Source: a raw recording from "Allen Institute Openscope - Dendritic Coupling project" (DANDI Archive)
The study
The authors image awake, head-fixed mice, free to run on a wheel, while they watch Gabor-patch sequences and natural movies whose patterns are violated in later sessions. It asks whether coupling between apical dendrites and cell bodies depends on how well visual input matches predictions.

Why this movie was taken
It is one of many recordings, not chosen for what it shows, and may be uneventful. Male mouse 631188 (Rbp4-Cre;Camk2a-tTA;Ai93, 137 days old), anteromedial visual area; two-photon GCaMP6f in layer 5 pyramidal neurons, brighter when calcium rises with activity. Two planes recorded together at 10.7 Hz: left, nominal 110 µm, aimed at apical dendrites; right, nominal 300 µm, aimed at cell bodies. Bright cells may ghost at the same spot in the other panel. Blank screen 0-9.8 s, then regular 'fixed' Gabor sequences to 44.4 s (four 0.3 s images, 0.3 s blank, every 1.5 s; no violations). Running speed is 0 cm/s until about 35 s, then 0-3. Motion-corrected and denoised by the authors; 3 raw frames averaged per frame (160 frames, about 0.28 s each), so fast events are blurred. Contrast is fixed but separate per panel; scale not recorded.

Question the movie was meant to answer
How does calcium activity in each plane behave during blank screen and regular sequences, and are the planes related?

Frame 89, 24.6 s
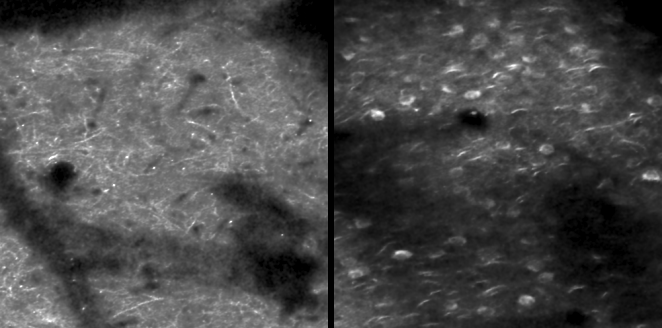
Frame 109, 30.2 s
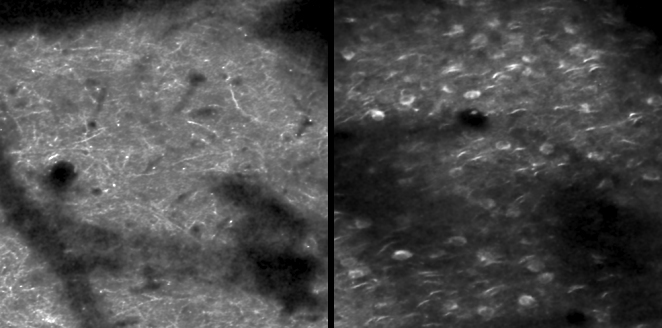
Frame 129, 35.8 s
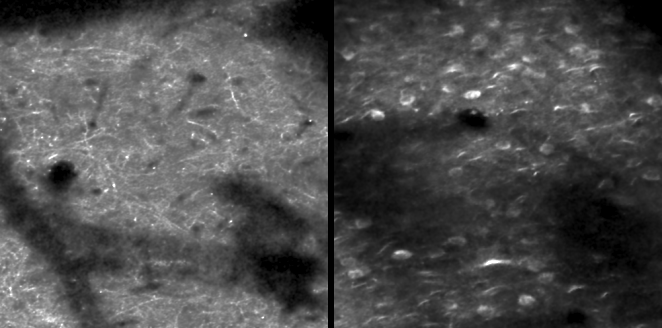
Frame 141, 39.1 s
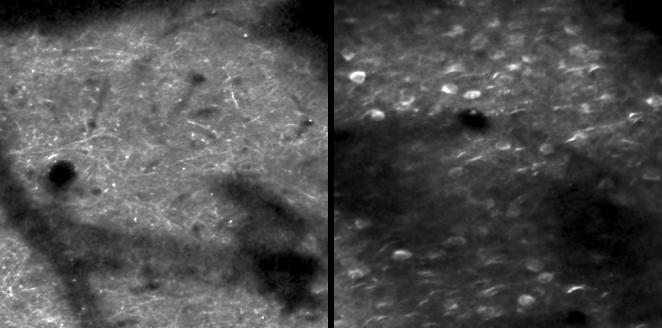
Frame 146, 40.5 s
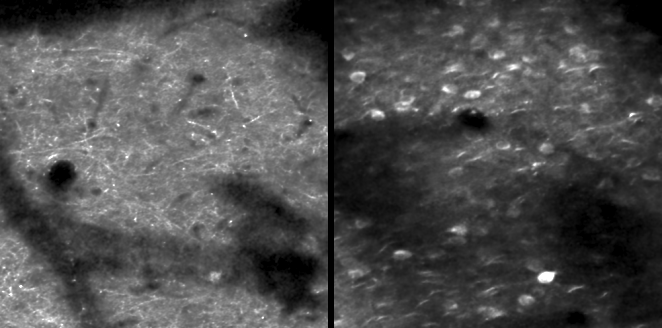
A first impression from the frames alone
A linked shallow-deep dendritic set fires on every other Gabor sequence, then is not noted again once running begins. Seen: the set rises at about 25.4, 28.5, 31.6 and 34.6 s (clear at 31.6 s in the sheets). These times are about 3 s apart, close to two 1.5 s sequences, and each falls about 0.5-0.8 s after an onset. My notes report no joint flash in the sequences between them, nor after running starts near 35 s. Established: layer 5 apical dendrites can produce regenerative calcium events, and strong events can be followed by reduced excitability. Inference: a single neuron may respond to a regular stimulus at half its rate, through refractoriness, adaptation or a slow internal rhythm, and running may disrupt this. Only four events were seen and they were picked after the fact, so an intrinsic rhythm of about 3 s or chance remains possible. The different positions argue against ghosting.

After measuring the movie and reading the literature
One neuron's four regular flashes, probably chance skipping
A deep process and three shallow dendrite pieces, probably of one neuron, lit up together four times about 3 seconds apart while the mouse watched images repeating every 1.5 seconds, but four events in one 10-second bout, with a weak fifth in between, do not show a true every-other-stimulus rhythm.

Untested first: whether orientation changed between sequences, what the unaveraged traces show, and whether the pattern recurs in the session. These are not available, so the cause is open.

A layer 5 pyramidal cell sends an apical dendrite upward that splits into tuft branches, so one neuron can appear as a deep process and separate shallow pieces. One such set is seen here: a deep elongated profile and three shallow pieces brighten together (r 0.82-0.92). Their different positions argue against ghosting. That they are one neuron is inference.

The timing is broadly as reported: strong events at about 25.5, 28.5, 31.6 and 34.6 s, in 4 of 22 sequences. Three details narrow it. A weak event with the deep profile's own pattern falls in a skipped sequence at 29.9 s, marginal in one shallow spot. The first ten sequences gave no clear response. Two shallow pieces were weak in the first two events and strong in the last two; greater loss of small events toward the tuft is known in V1 (PMC6974354).

Is the alternation more than luck? The evidence is divided. Against luck: if events may fall anywhere, spacing this regular has p 0.002 within the bout, and only 0.046 such trains are expected in six movies. For luck: if events are tied to the stimulus cycle, only their order matters. Then alternation has p 0.028 before counting all cells inspected, and two independent runs against 0.54 expected across five Gabor movies is unremarkable (p 0.10). Tying to the cycle is modest in this deep plane (p 0.0125) and absent in the shallow one. I also tested whether cells generally skip after responding: in 98 other source traces they do not (49 one-sequence gaps, 49.0 expected). No other movie had the strict train (0 of 5).

A stimulus account stays open. In the sister dataset mean orientation is drawn at random for each sequence, so a tuned cell would skip. The record does not say whether 'fixed' prevents this. Other cells here show no significant parity pattern.

Running cannot be blamed: there is one onset, the bout may simply have ended, and focus drifts slightly then. Frame averaging cannot make a 3 s rhythm, but the authors' processing spreads events over about 2.8 s either side and may hide weak responses.

Chance skipping by an unreliable neuron is my best account, at about 60%. Refractoriness or a 3 s rhythm would need many more events.

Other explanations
1. Stimulus differences between sequences (about 20%). In the sister OpenScope Gabor data each sequence has a randomly chosen mean orientation from four (PMC10192216; PMC10860604), so a tuned cell would skip. Untested: this dandiset's 'fixed' block may hold orientation constant; the record does not say. Against: other cells here show no significant same-parity similarity (peak measure p 0.15 left, 0.09 right; rise measure 0.90, 0.62).
2. Refractoriness, adaptation or a period-two response (about 8%). For: order, spacing, strong response then little. Against: event at 29.9 s directly after a strong one, no general skipping in 98 other source traces. Untested in this cell beyond four events.
3. Intrinsic rhythm of about 3 s (about 10%). For: p 0.002 regularity without assuming stimulus locking. Against: silent in blank and in ten sequences, one bout. Four equally spaced events cannot separate it from stimulus locking, since any 3 s train is locked to a 1.5 s cycle.
4. Artefact (about 2%). Different positions and shapes, negligible xy shift and large signals oppose ghosting or motion.
5. Running stops the set: untestable with one running onset; the bout ending by itself and focus drift explain it equally.

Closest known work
Nearest opened: PMC6974354, V1 layer 5 soma, trunk and tuft imaged semi-simultaneously. Same: correlated soma-tuft transients; about 40% of somatic events, mostly small, fade toward the tuft, like the weak s1 and s3 in events 1-2. Differs: drifting gratings or darkness, V1 rather than AM; alternation not addressed in passages read. It found running and visual stimulation changed activity, not coupling. Left as new: only one possible alternating bout in AM, unproven.
PMC10192216 (opened): sister data with this sequence and random mean orientation; V1, planes recorded separately.
PMC10860604 (opened): same stimulus, violations over days.
PMC4224415 (abstract opening only): slow afterpotentials in visual cortex slices, a lead for refractoriness.
PMC7615995 (opening only): 1:2 entrainment of gamma by brain stimulation, a different system.

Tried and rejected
Ghosting: rejected for the three shallow sites. xy motion and repeated frames: rejected. General skipping or refractoriness across 98 other source traces: not found. Population alternation: not significant here; rise measure p 0.008 in rec_15983876 right and 0.021 in rec_15984550 left, 2 of 10 panels, uncorrected; peak measure p below 0.05 in 5 of 10 but may reflect slow trace decay. My first vector strength (0.25) counted overlapping sources; the deduplicated value with this set excluded is 0.187. First template test for 29.9 s was negative (deep r -0.44) because its baseline held the 28.5 s event's decay; rerun in a check. Pre-bout ramp as biology: rejected as mainly a processing pedestal. Phase drift 0.62 to 0.83 s: below frame resolution.
RAW DATA HANDLING: three-frame averaging (0.28 s) blurs onset and cannot create 3 s spacing. The authors' processing spreads events about 2.8 s each way and may hide weak responses in skipped sequences, making alternation look cleaner. The excerpt shows one bout of a long session, and the bout was picked after viewing.

